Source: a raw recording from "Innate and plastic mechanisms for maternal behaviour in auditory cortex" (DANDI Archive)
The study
The authors image calcium in excitatory or inhibitory neurons of the auditory cortex of female mice while playing pure tones, recorded pup distress calls or altered calls. They ask how much of the cortex's sensitivity to pup calls is innate, and how experience with pups and oxytocin shape it.

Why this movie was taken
It is one of many recordings, made in each mouse at stages of co-housing (naive, first retrieval, 24 h later) and with several sound sets. This is mouse NV41 (C57BL/6), a virgin female co-housed with a mother and litter, 24 h after she first retrieved pups. Pitch-shifted versions of a pup call were played; the session name suggests call 61f (listed as a prototype) shifted by 3, 6 and 9 semitones, our reading. Sound times are not stored. In vivo two-photon imaging, one grey panel: a calcium indicator (type not recorded) in inhibitory neurons, brighter as calcium rises with firing. About 3.9 frames per second; 58.62 s excerpt (raw frames 590-823 of 980). Running mean of 5 frames (1.3 s) blurs fast changes; light smoothing, fixed contrast, enlarged 1.5-fold. Fine flickering grain is photon noise. No motion or bleaching correction; scale unknown; view may be rotated or mirrored.

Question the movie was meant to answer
Do inhibitory neurons in the auditory cortex change in brightness while pitch-shifted pup calls are played, and if so, which ones and when?

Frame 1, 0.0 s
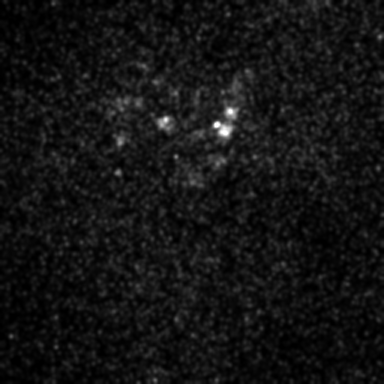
The cells on view are inhibitory interneurons of the auditory cortex, a GABA-releasing minority of cortical neurons. They receive excitation from thalamus and neighbouring pyramidal cells, and their output limits how strongly and for how long those cells answer a sound. When an interneuron fires, calcium enters through voltage-gated channels and the indicator brightens. The calcium then clears more slowly than the spikes that caused it, so bursts should appear as rises with slower decays. Other work suggests that experience with pups and oxytocin shift the balance of inhibition and excitation for pup calls. Here, a day after this female first retrieved, pitch-shifted calls test how far her interneurons' responses tolerate a change in pitch.

At the start, only a few interneurons stand out: a tight group of two cell bodies with a small, very bright spot beside them, and a separate soma a short distance away. Fainter patches around them are probably dim or out-of-focus cells and neurites, and a weak streak leading from the group may be a dendrite. One frame cannot separate recent firing from high resting calcium or strong indicator expression, and the compact spots could be a neurite in cross-section or autofluorescent material. Only changes over time will identify active cells.

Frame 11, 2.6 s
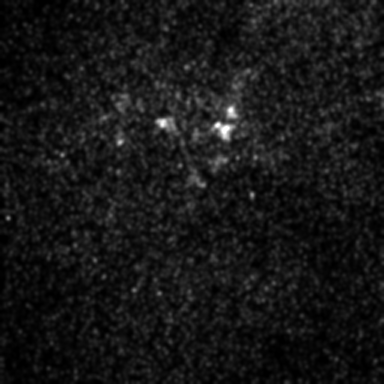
The bright interneurons hold roughly steady calcium over these 2.6 s. Neither the grouped cells nor the separate soma shows a clear rise and decay, so no response to a call can be assigned here. Steady brightness does not mean silence: sparse or tonic spiking, or simply high resting fluorescence, would look the same.

The main change is a thin process that becomes traceable from about 1.8 s, running from beside the separate soma to a dim patch below the group. It is probably a dendrite of one of these two cells, though a neurite merely passing both is possible. Calcium entering it could make it visible, but the separate soma's bright part shifts to one side and the grouped cells' outlines also change, without a matching brightening. A small shift of the tissue through the focal plane is therefore the likelier cause. The weak streak I suggested as a dendrite of the group is now only a vague patch, so that reading is weaker.

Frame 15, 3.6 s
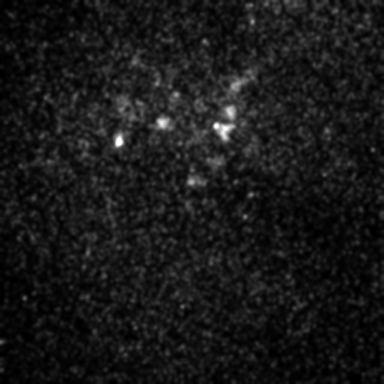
Fine neurites across the imaged cortex probably share a brief calcium rise, and a compact structure on the far side of the separate soma from the group rises with them. The diffuse signal between the cell bodies starts climbing near 2.3 s and peaks around 3.3 s, about a quarter above its earlier level in the half of the field that holds the cells and much less elsewhere. The compact structure is a faint point at 2.6 s, brightens clearly from about 3.1 s, and by 3.6 s has nearly tripled and rivals the brightest cells. It may be a neurite in cross-section or the edge of a cell body lying mostly out of focus. The streak beyond the group's upper cell brightens over the same second, which fits a dendrite taking part.

The grouped cells and the separate soma do not brighten, so a general gain in light cannot explain this. The rise is also too uneven for stray light. The tissue slides slightly sideways as the event begins, so movement may contribute, and a burst of sound-driven or arousal-linked input is only a guess without sound times.

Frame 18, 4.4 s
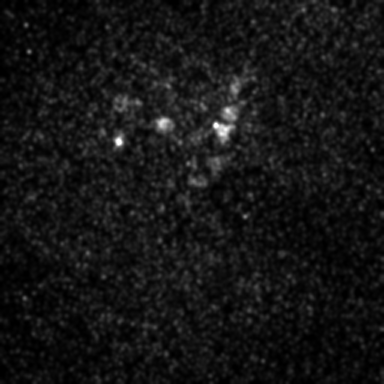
The shared calcium rise in the neurites is already ending. The diffuse signal between the cells falls back almost to its earlier level by 4.4 s, and the streak beyond the group's upper cell dims with it. The compact structure peaks at about 3.8 s, then starts to lose signal and shrinks to a small round point by 4.4 s, still among the brightest in the field. Its slower fall suggests that it took up more calcium than the surrounding neurites, or is clearing it more slowly.

The interneuron cell bodies do not follow. The group's two cells, the bright spot beside them and the separate soma all hold steady within photon noise, so their small changes of outline need no focal shift or firing. A dim patch near the compact structure resolves into a faint ring, probably an interneuron whose indicator fills the cytoplasm but not the nucleus. An input that reaches neurites without driving these somata to fire strongly would look like this, although the neurites could also belong to cells outside the plane.

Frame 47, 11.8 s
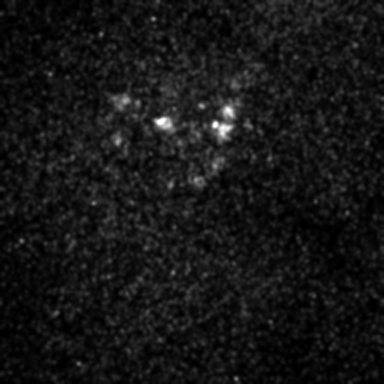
The compact structure completes a single calcium transient, most likely after a brief burst of firing or local dendritic activity. It loses half of its rise by about 4.7 s, falls to a dim level by 5.1 s and reaches its earlier level near 7 s. It stays there apart from a small flicker near 8 s. A rise of about a second, a fast initial fall and a slower tail fit calcium entering quickly and then being pumped out and released by the indicator, though the running mean sets the shape of the fast part. A local movement is not excluded.

The separate soma is somewhat brighter from about 6.2 s and again near 11.8 s, probably modest firing. The dim ring-like cell rises with it, roughly doubling to a peak near 8.4 s and falling back by about 9.2 s, which suggests input that reaches both. The grouped cells and their bright spot show no transient, and neither does the dim cell below them, so whatever drove the compact structure did not recruit these interneurons together.

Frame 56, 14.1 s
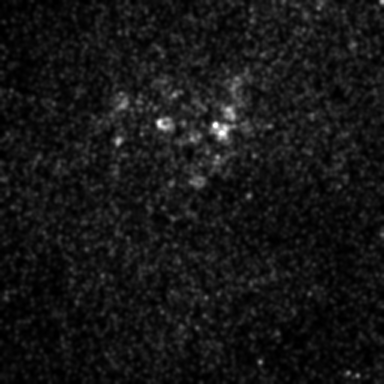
The separate interneuron shows a modest calcium transient: its signal peaks near 12.0 s and drops by about a third by 13.3 s, as expected when a short bout of firing ends and calcium is cleared. As it dims, its body opens into a ring with a dark centre by 13.8 s, still brighter on one side. Calcium indicators usually stay in the cytoplasm and out of the nucleus, so the ring supports a healthy cell body. A soma that looks solid when bright and ringed when dim does not need a change in depth.

The other interneurons do not share this event. The group's upper and lower cells vary in outline by no more than photon noise would produce, and the spot beside them is steady. The dim cell below the group and the ring-like cell stay low. The diffuse signal between the cells rises slightly from about 12 s, which may be weak activity in neurites. A small spot beyond the soma, at the site of the early transient, sharpens only slightly. One cell's modest firing cannot be assigned to a call.

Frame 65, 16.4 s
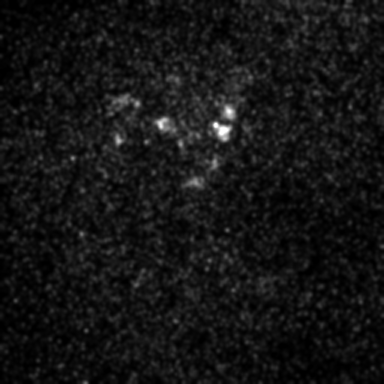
The interneurons hold roughly steady calcium over this interval, and none shows a transient. The group's lower cell looks broader from about 14.8 s and its upper cell more compact by 16.4 s, but both changes are of the size that photon noise gives in cells this bright, so neither extra firing nor a change in depth need be invoked. The bright spot beside them is steady too.

The separate soma stays at the lower level it reached at 13.3 s. Its dark centre is less distinct from about 14.8 s and its signal is one-sided at 16.4 s, again without a change in total brightness, so the cell is resting rather than responding. The dim cell below the group and the ring-like cell remain faint and irregular, as weakly active or lightly labelled cells would. The structure that carried the early transient stays near its resting level, so that event has not repeated. Any call played in this window left no visible mark on these cells, although sparse spiking could pass unseen.

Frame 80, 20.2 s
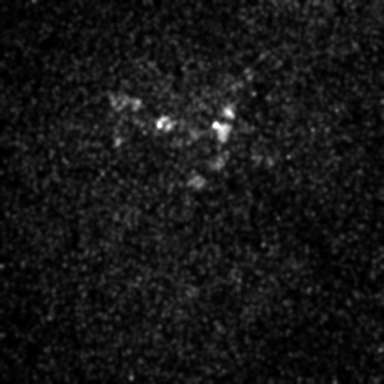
Two interneurons probably fire together for the first time. From about 18.2 s the dim cell below the group rises to nearly twice its level, peaking near 18.9 s. Over the same second, a small body beside the ring-like cell, on the side facing the separate soma, roughly doubles and peaks near 19.2 s. Both are lower again by about 20.2 s. Parallel rises and falls in two separated cells suggest a shared excitatory drive, such as local pyramidal cells or a thalamic volley, though a common neuromodulatory input would also fit.

A tissue shift explains this poorly, because the grouped cells lying between them, and the very small spot beside those cells, keep their signal within photon noise. The separate soma gains slowly from about 17.4 s and shows a dark centre from 19.5 to 20.2 s, with one bright point on its rim, which restores the nuclear reading of its ring. The site of the early transient stays near rest. The joint event could follow a call, but nothing in the recording marks when one was played.

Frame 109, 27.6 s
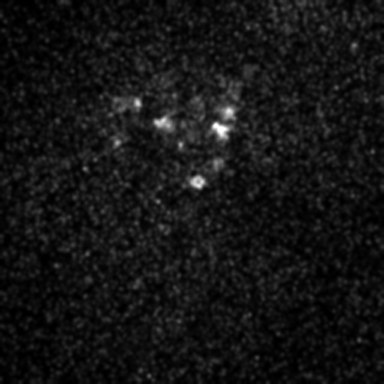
The interneuron below the group and the small body beside the ring-like cell again raise their calcium together at the end of this interval, probably from a shared burst of firing. The lower cell peaks modestly near 22.3 s on its own, falls back by 24.6 s, then climbs from about 25.1 s to a compact bright ring with a dark centre by 27.6 s, about double its 24.6 s level. The body beside the ring-like cell is faint until about 26 s and more than doubles by 27.6 s. The dark centre fits a nucleus that excludes the indicator. No decay has followed yet.

The separate soma follows a different course. It rises by about half between 19.5 and 21.5 s, stays high with a peak near 24.3 s, and has lost most of this gain by 27.6 s, as slow, sustained firing would produce. The ring-like cell also rises early, with a peak near 22.3 s. The grouped cells and their spot remain steady throughout, so the changes are selective and a shift of the whole tissue is unlikely. Different interneurons are therefore active at different times.

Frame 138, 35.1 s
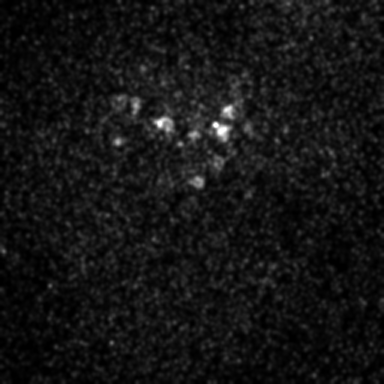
The interneuron below the group has probably fired in two bursts, because its signal falls, recovers and falls again in place. It peaks near 28.2 s, dims to a weak ring by about 30 s, is bright again by 31.5 s and declines to a dim body by 33.8 s. The outline and dark centre persist as it fades, so this meets the decay test I set and favours calcium clearance over a change in depth.

It does not act alone. The small body beside the ring-like cell falls with it after 28 s and rises with it again from about 31 s, peaking a little later, near 32.5 s, and decaying more slowly. The separate soma also gains about half again between 29.7 and 31.2 s and loses most of it by 32.8 s. The group's lower cell and its spot stay steady, so this is coordinated activity in a subset of interneurons. A dim patch between the separate soma and the group brightens briefly near 34.8 s. Two peaks about 3.3 s apart could follow repeated sounds or spontaneous firing; without sound times, this movie cannot distinguish them.

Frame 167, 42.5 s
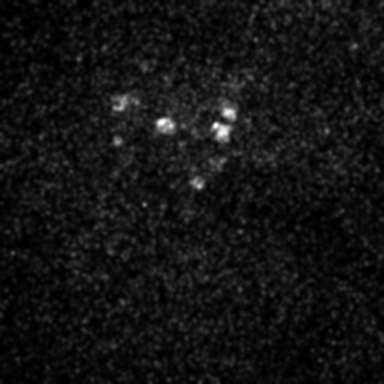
The interneuron below the group keeps rising and falling, most likely from repeated brief firing. It brightens sharply from 35.1 s to a peak near 36.6 s, dims by 37.9 s, makes a smaller gain near 38.9 s, forms another bright ring at 41.2 s and fades by 42.5 s. The small body beside the ring-like cell shares the main swings: it climbs from 35.8 s, stays high from 37.9 s, peaks near 41.0 s and falls to less than half by 42.0 s. A common drive to these two cells is the simplest account.

Focal shifts are a weak alternative. The two cells keep their ring and arc outlines as they brighten, the grouped cells stay steady, and so does the very small spot beside them, the kind of structure whose signal axial motion disturbs most (PMC7318612). The small spot beyond the separate soma, which carried the early transient, is clearer at 35.1 and 42.5 s but changes little. The separate soma is only slightly raised around 36.3 s. Peaks about 3 to 5 s apart still cannot be tied to calls.

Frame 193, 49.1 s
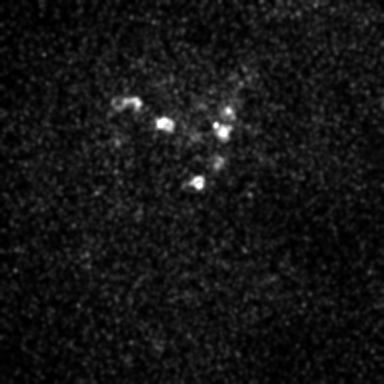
The same two interneurons raise their calcium together again, in the strongest joint event so far. The cell below the group is dimmest near 43 s, recovers partly by 45-46 s, then climbs to a peak near 48.1 s and stays a bright ring at 49.1 s, with a short process leading away from it. The small body beside the ring-like cell, on the side facing the separate soma, gains signal from about 45.8 s and is a bright arc from 47.3 to 49.1 s, about four times its level at 43 s. Its arc suggests the rim of a soma around a nucleus. It lies well away from the site of the early transient, which stays faint here, so these are different structures.

Shared excitation is the likeliest cause, since the grouped cells stay steady while these two swing in parallel. The separate soma gains gradually from about 47 s, and a dim body between the group and the lower cell begins to brighten near 48.6 s, so activity may be spreading to further cells. This peak comes about 7 s after the last, which leaves no regular spacing. No decay has followed yet.

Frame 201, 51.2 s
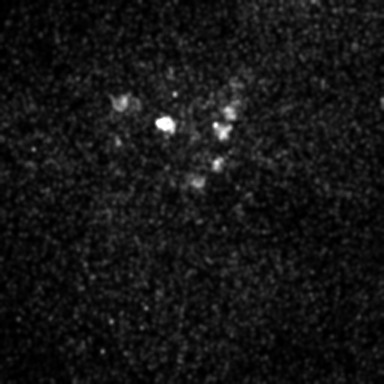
Activity passes from one set of interneurons to another. The cell below the group and the arc beside the ring-like cell lose signal together, both about halfway down by 50.2-50.4 s, leaving a thin, faint ring and a dim, cup-shaped rim by 51.2 s. That is the decay expected as calcium is cleared after their shared burst.

As they fade, three other bodies brighten. The ring-like cell jumps by about half near 49.7 s and peaks near 50.7 s, the separate soma builds to its brightest so far by 51.2 s, and the dim body between the group and the lower cell has about doubled since 48.1 s and tightens into a brighter patch. Each gain is confined to its own cell, and the grouped cells and their spot hold steady, so calcium is likelier than a change in depth. A hand-over of this kind could arise if the interneurons inhibit one another and the first pair's silence releases the second set, or if separate inputs arrive in sequence. The movie cannot tell these apart, and no call can be assigned. The site of the early transient stays faint.

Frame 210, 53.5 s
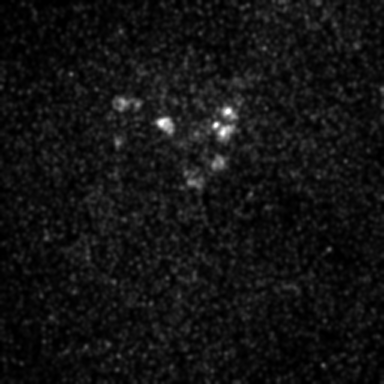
The second set of interneurons now clears its calcium almost in step. The separate soma peaks at about 51.5 s, stays full and bright until about 52.0 s and has lost half of its gain by 53.0 s, becoming a smaller, wedge-shaped body by 53.5 s. That is the decay I asked for. The ring-like cell fades from its 50.7 s peak, most clearly after 52.7 s. The body between the group and the lower cell reaches its own peak near 52.7 s and then loses signal too. A synchronous fall suggests that a common drive ended, or that inhibition arrived on all three.

The cell below the group and the arc beside the ring-like cell show a small, brief rise together near 52.2 s, so they remain coupled even at low activity. The group's upper cell seems to gain a bright core from about 52.7 s, but this is within photon noise, and its neighbours in the group hold steady. The co-activity is therefore restricted to part of the imaged interneurons. Whether sound, movement or internal state drives it is not shown.

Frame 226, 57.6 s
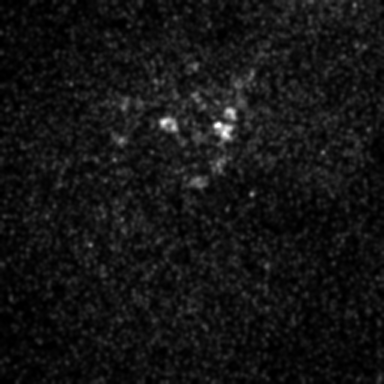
The interneurons that had been active are now quiet together. The separate soma keeps losing signal until about 56.3 s, the ring-like cell falls to a faint level by 55.3 s, and the body between the group and the lower cell returns to its earlier dimness by about 55 s. The lower cell and the arc beside the ring-like cell stay low. With several cells at rest at once, a lull in shared excitation is likely. The diffuse signal between the cells also dips near 53.7 s, which fits reduced neurite activity.

The tissue slides slightly sideways during this interval, by a small fraction of a cell's width, so a small change in depth may deepen the dimming of the separate soma and ring-like cell. The grouped cells and their bright spot stay strong, which limits how large that can be. The separate soma recovers part of its signal as a bright, dark-centred ring by 57.6 s, either renewed firing or the soma moving back through the plane. The flicker of the group's upper cell is within photon noise. No call-like response shared across the cells is seen.

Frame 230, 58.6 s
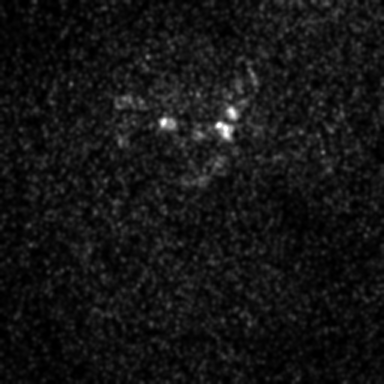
No interneuron shows a clear calcium rise as the excerpt ends. The group's upper cell becomes a compact, brighter body from about 58.1 s, but this gain is within photon noise. A thin line also sharpens beyond it at 58.4-58.6 s while the tissue slides further sideways, so a process entering the plane is likelier than calcium filling a dendrite. The cell below the group dims again after a small rise near 57 s, the separate soma keeps its partial recovery, and the group's lower cell and its spot hold steady.

Over the whole excerpt, the cell below the group and the small body beside the ring-like cell are the strongest candidates for activity, rising together several times between about 18 and 50 s. The separate soma, the ring-like cell and the body between the group and the lower cell form a second set that peaked just afterwards, at 50.7-52.7 s. The early transient was a single event at another site, during a diffuse rise in the neurites. None can be assigned to a pitch-shifted call without sound times.

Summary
Auditory cortical interneurons turn thalamic and local excitation into GABA release, which restrains neighbouring cells. Their spikes admit calcium quickly and clearance is slower, so the indicator should rise fast and fade gradually. Early on, diffuse signal between the cells, probably from fine neurites, rose for about two seconds and peaked near 3.3 s. A compact structure beyond the separate soma nearly tripled with it, peaked at 3.8 s and was back at rest by about 7 s. From 18 s, the cell below the group brightened repeatedly, near 19, 22, 28, 31.5, 36.6, 41 and 48-49 s. A small body beside the ring-like cell joined it at most of these peaks, sometimes about a second later. As this pair faded after 49 s, the ring-like cell, the separate soma and a body between the group and the lower cell brightened, peaked at 50.7-52.7 s and fell by about 55 s. The grouped cells and their bright spot stayed steady within photon noise, which argues against focal shifts as the main cause. Slight sideways slides at the start and end leave a smaller contribution possible there.

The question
The movie answers this partly. Some interneurons change in brightness, and several change together: the cell below the group with the body beside the ring-like cell (correlation 0.81 over the excerpt), and the separate soma with the ring-like cell (0.81, helped by their shared late peak). The grouped cells show no clear transient. The movie cannot show that calls caused any change or that pitch mattered, because sound times are missing and peak spacing is irregular, from about 3 to 7 s. Spontaneous firing, movement or arousal could drive the same pattern. It also cannot show an effect of co-housing, since only one session is seen.

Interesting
1. The cell below the group and the body beside the ring-like cell rise and fall together near 19, 28, 31-33, 36-38, 41 and 48-49 s, while the grouped cells do not. They could share input or belong to one interneuron subtype. Confidence in the co-activity is fairly high, in its cause low. Subtype labelling, sound times and a record of the animal's movement would test this.

2. Near 50 s the pair fades as the ring-like cell, the separate soma and the body between the group and the lower cell brighten. Mutual inhibition or inputs arriving in sequence could produce such a hand-over. Confidence is low, because it was clear only once. Longer recordings, and silencing one subtype, would show whether it recurs and what it needs.

3. The diffuse rise near 3.3 s spreads through the part of the field that holds the cells, without brightening the grouped somata. It may be calcium in neurites after a sound or a change in arousal, but the tissue was also sliding slightly. Confidence in the event is high, in its cause low. A calcium-independent marker, sound times and a motion record would separate these.

